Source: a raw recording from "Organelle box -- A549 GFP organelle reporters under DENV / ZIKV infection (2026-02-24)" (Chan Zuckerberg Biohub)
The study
Live A549 human lung adenocarcinoma cells, each well carrying one GFP-tagged organelle marker, are imaged in 3D every 6 hours on a spinning-disk confocal: two uninfected wells, one with dengue virus and one with Zika virus for each marker.

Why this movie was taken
It is one field of many in a survey of organelles during infection, not chosen for what it shows; it may be uneventful. This is Zika well D5 (9 fields, which may overlap and are not independent replicates). Left: GFP-RAB11A, a marker for recycling endosomes, as a maximum projection that may not span the full cell depth; gamma 0.7, fixed contrast, brightest parts can saturate. Right: label-free phase of the same field, one plane, reconstructed from brightfield. There are only 4 frames, at 0, 6, 12 and 18 h after the first; filming began a few hours after virus was added, exact delay and dose not given. Scale 0.352 µm per pixel. No channel reports which cells are infected. Cells can move, divide or detach unseen between frames; bleaching, drift and focus are uncorrected.

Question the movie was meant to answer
Do the distribution and brightness of the RAB11A signal, or the shape and number of the cells, change over 18 h in a Zika-exposed well, and would any change differ from uninfected wells?

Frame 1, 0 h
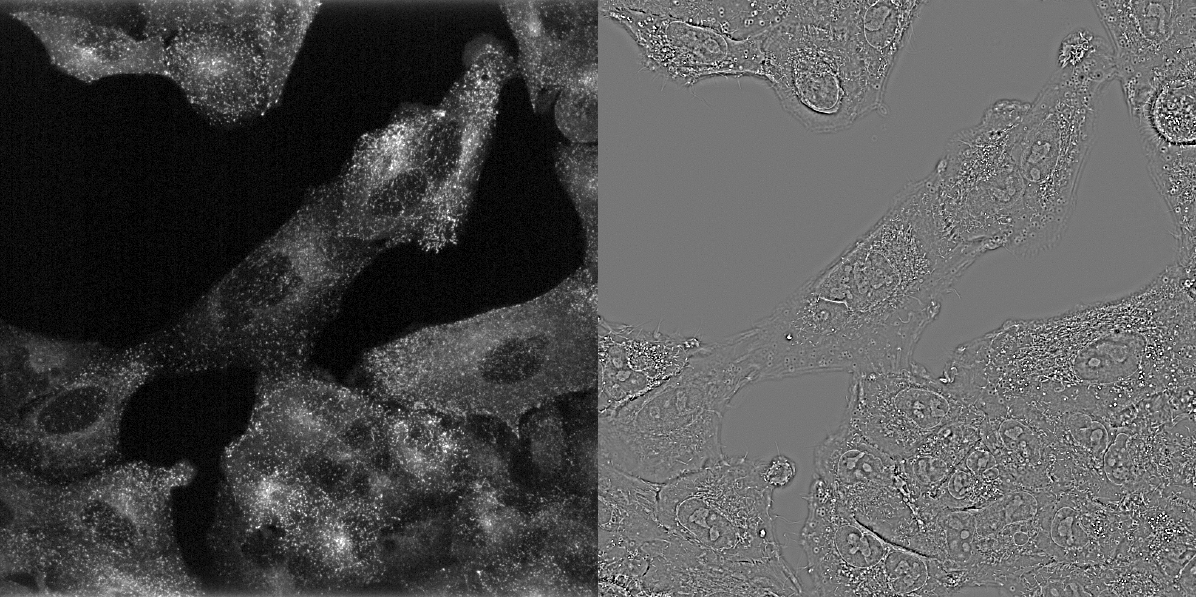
These A549 lung epithelial cells sort internalised receptors and membrane through recycling endosomes, which carry RAB11A. In its GTP-bound form, RAB11A recruits motor adaptors and tethering factors that move cargo between a pericentrosomal store and the plasma membrane. Zika virus enters by endocytosis and replicates on ER membranes. Work on the related West Nile virus implicates recycling endosomes in the export of new particles, so infection could plausibly shift this compartment or its traffic. The 18 h series asks whether it does.

At this first time point, already a few hours after virus was added, the recycling system looks organised. RAB11A marks many separate puncta across the cytoplasm, around darker nuclei, and several cells in the lower island also gather it into a bright juxtanuclear cluster, probably around the centrosome. In the chain of elongated cells bridging the cell-free gap, endosomes crowd into one ruffled margin, suggesting delivery of membrane to a protruding or retracting edge. Marker level varies between neighbours, probably from differences in expression and cell thickness, so it cannot identify infected cells. Most cells are spread, with intact nuclei and nucleoli; one large rounded cell near the upper right edge may be entering mitosis or detaching. Nothing yet distinguishes this field from healthy culture.

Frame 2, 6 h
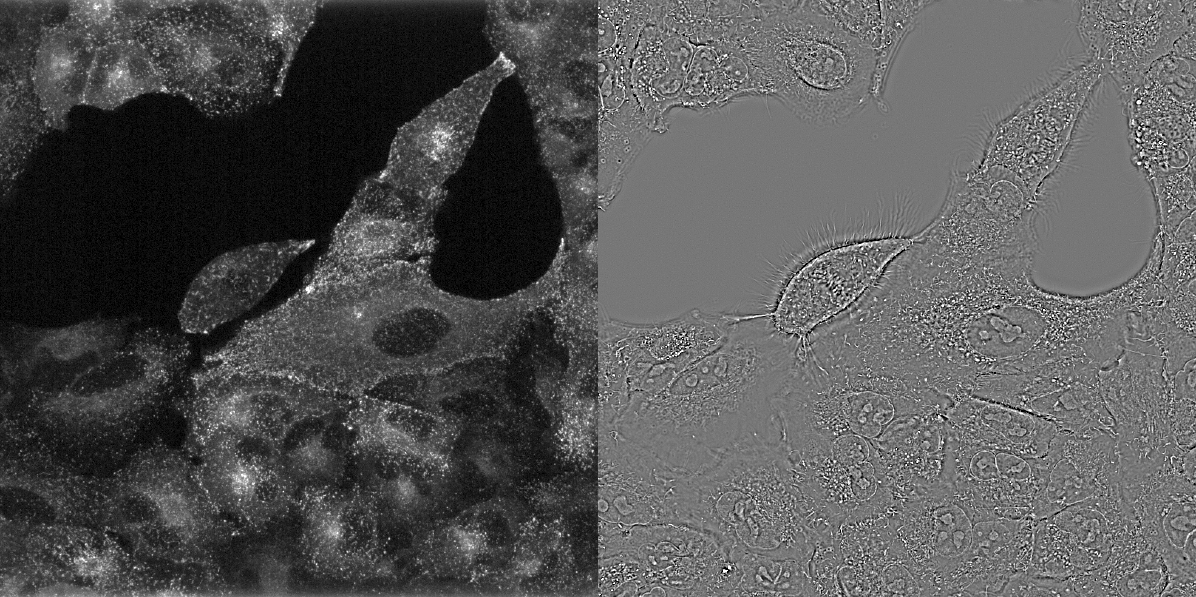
The epithelium is rearranging by migration and division while its recycling compartment stays organised. The large cell right of the gap, which had RAB11A puncta crowded toward its blunt front, has advanced to meet the bridge; its nucleus moved roughly 37 µm (drift uncorrected), and the same nucleolar pattern, one small round body beside one large one, supports its identity. RAB11A puncta now line much of its margin against neighbours, consistent with recycling adhesion proteins such as E-cadherin to new contacts, though cargo is not labelled. The small gap at lower left has also closed.

The bridge, meanwhile, has narrowed and lost its bright ruffled margin. A spindle-shaped cell beside it has no visible nuclear outline and carries a dense band across its middle, so it is probably in metaphase. Its fringe of fine retraction fibres fits this: cells entering mitosis disassemble focal adhesions and pull in their margins, leaving such fibres (PMC9106588). It has also scattered its endosomes, with some enriched at one tip. The tapered cell above has pulled in the same way and lacks a clear nucleus, so it may be entering division too, though it keeps a compact central RAB11A cluster. Neither retraction needs infection to explain it. The rounded cell at upper right is gone, its fate unseen.

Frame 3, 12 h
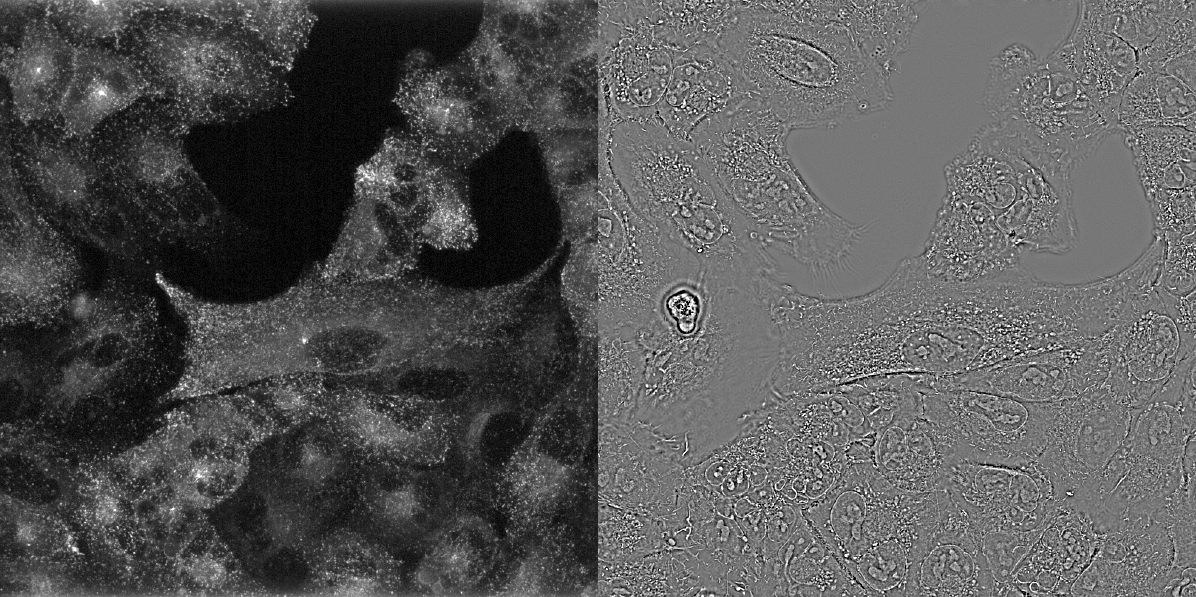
The epithelium keeps closing the gap by spreading and migration, and its recycling compartment still shows no shared shift. Cells from the upper sheet have moved into the open space and now nearly meet the lower island; one leaves retraction fibres at its trailing or withdrawing edge. The large cell has stretched across the gap with smooth concave margins between anchored corners, as expected of a contractile cell under tension. Its RAB11A puncta are dispersed, with extra signal at the pointed left corner, where recycling could supply membrane or integrins, and a compact bright spot sits beside its nucleus.

The spindle and tapered cells can no longer be identified. The bridge now holds flatter cells, some with RAB11A crowded into peripheral lobes, and at least three nuclei lie close together there. That would fit division and respreading, but no daughters can be traced across six hours, so the fate of either cell is unknown. A small, refractile round body with faint diffuse marker lies over the left cells, probably a dying cell or fragment; its origin and any link to virus are unknown. Other cells keep puncta and juxtanuclear clusters.

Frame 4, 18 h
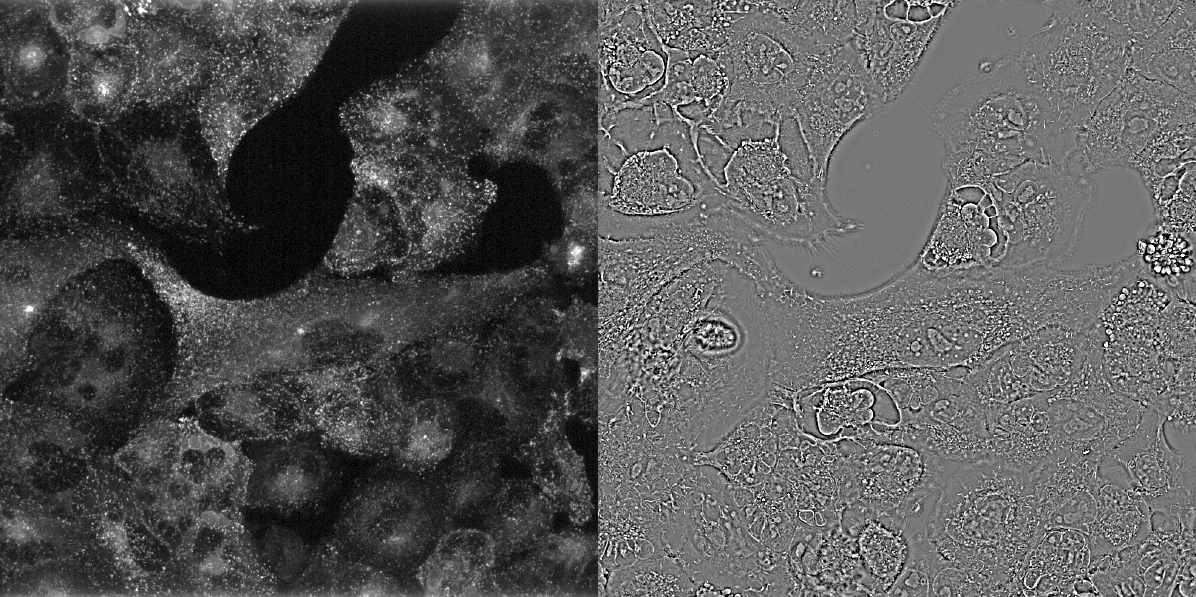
Several cells now change their internal architecture while neighbours keep migrating. The clearest change is large, smooth-walled clear compartments, up to about 10 µm across, probably vacuoles: in a bridge cell, a cell at the top edge, and one just below the large cell, where they surround a compact, lobed cell body. In the upper left sheet, granular cytoplasm and nuclei have drawn into sharp-edged masses among clear areas crossed by thin strands. Those areas still carry sparse RAB11A puncta and faint marker above the level of the cell-free gap, so they are probably vacuoles or thinned cytoplasm, not bare substrate. Zika causes ER-derived vacuolation in other human cells (PMC6971992). Similar large compartments appear in another field of this well and not in three uninfected fields at this time, so infection is a plausible cause, though no label shows which cells are infected.

At the right edge one cell has rounded into a cluster of blebs with concentrated RAB11A signal, as in apoptosis, though rounding alone would pile up signal. The cell below it has a beaded surface, which uninfected cells can also show. The refractile body over the left cells persists.

Recycling endosomes do not change together. The vacuolated bridge cell keeps its puncta; some dot the outer edge of its clear compartment without forming a continuous rim, weak evidence against a recycling-endosome origin. The large cell retains its perinuclear spot and crowds endosomes toward its left end, which has lengthened along the gap, while cells above still narrow it.

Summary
A549 cells use RAB11A recycling endosomes to return receptors, adhesion proteins and membrane to the surface, from a store near the centrosome and through scattered puncta. At 0 h, most cells are spread, with dispersed puncta, juxtanuclear clusters in some, and endosomes crowding one ruffled margin of the bridge. By 6 h, the large cell has advanced about 37 µm to join the bridge, with RAB11A along its borders; its nucleolar pattern supports its identity. Two neighbours have pulled in, leaving retraction fibres; one carries a dense mid-cell band and is probably in metaphase. By 12 h, the sheets have spread into much of the gap, the large cell is stretched between anchored corners, and a small refractile body lies over the left cells. At 18 h, a subset changes: several cells hold large clear compartments, upper-left cells have drawn their cytoplasm into compact masses among clear, strand-crossed areas, and one right-edge cell is a cluster of blebs. Other cells still extend into the remaining gap. The recycling compartment rearranges cell by cell, probably with migration, division and shape, and never shifts as one population.

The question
The movie answers this partly. RAB11A shows no shared redistribution: puncta and juxtanuclear clusters are present in all four frames, although local concentration follows particular cell margins and, at 18 h, the blebbed cell. Mean marker brightness over cells falls about 6% in 18 h; it falls 2–16% across three uninfected fields and 13–15% in two other fields of this well, so no Zika-specific trend is seen, with bleaching and thickness uncorrected. Cells cover more of the field: cell-free area falls from about 34% to 9%, against 37% to 9%, 37% to 13% and 22% to nearly zero in the uninfected fields, so gap closure looks normal. Division and immigration cannot be separated, and deaths are not countable.

The late change in cell structure is what differs. Strong label-free contrast roughly doubles here, from 5% to 11% of the field, and rises from about 5% to 9% in two other fields of this well, but only to 5–8% from 4–6% in the uninfected fields, which show no comparable large clear compartments. Beaded surfaces, blebs and rounded cells also occur without virus. In another study, A549 cells given a high Zika dose began rounding at about 24 h (PMC9431523), so this timing is compatible with a Zika effect. One infected well and no infection label leave the cause unproven.

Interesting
1. A compact RAB11A spot stays on the same side of the large cell's nucleus from 6 to 18 h, facing the end where endosomes crowd at 18 h. It may be a centrosomal store oriented toward that end. Moderate confidence in the pattern, low in the cause. Test with a centrosome marker, minute-scale imaging and brief microtubule depolymerisation.

2. Large clear compartments at 18 h have no continuous RAB11A rim, though puncta dot the edge of one. They could be swollen ER, macropinosomes or late endosomes. The one just below the large cell surrounds a lobed body, probably nucleus and cytoplasm indented by vacuoles, since a similar cell appears in another field of this well; a cell-in-cell structure remains possible. Moderate confidence in the pattern, low in the origin. Test with ER, LAMP1 and membrane markers in 3D, plus Zika envelope staining.

3. The change is patchy, with vacuolated or blebbed cells near spread, migrating ones. Infection may be asynchronous, or local crowding and stress may be responsible. Moderate confidence in the patchiness, low in the cause. Test with a live infection reporter and a caspase sensor, compared with uninfected fields at matched density.

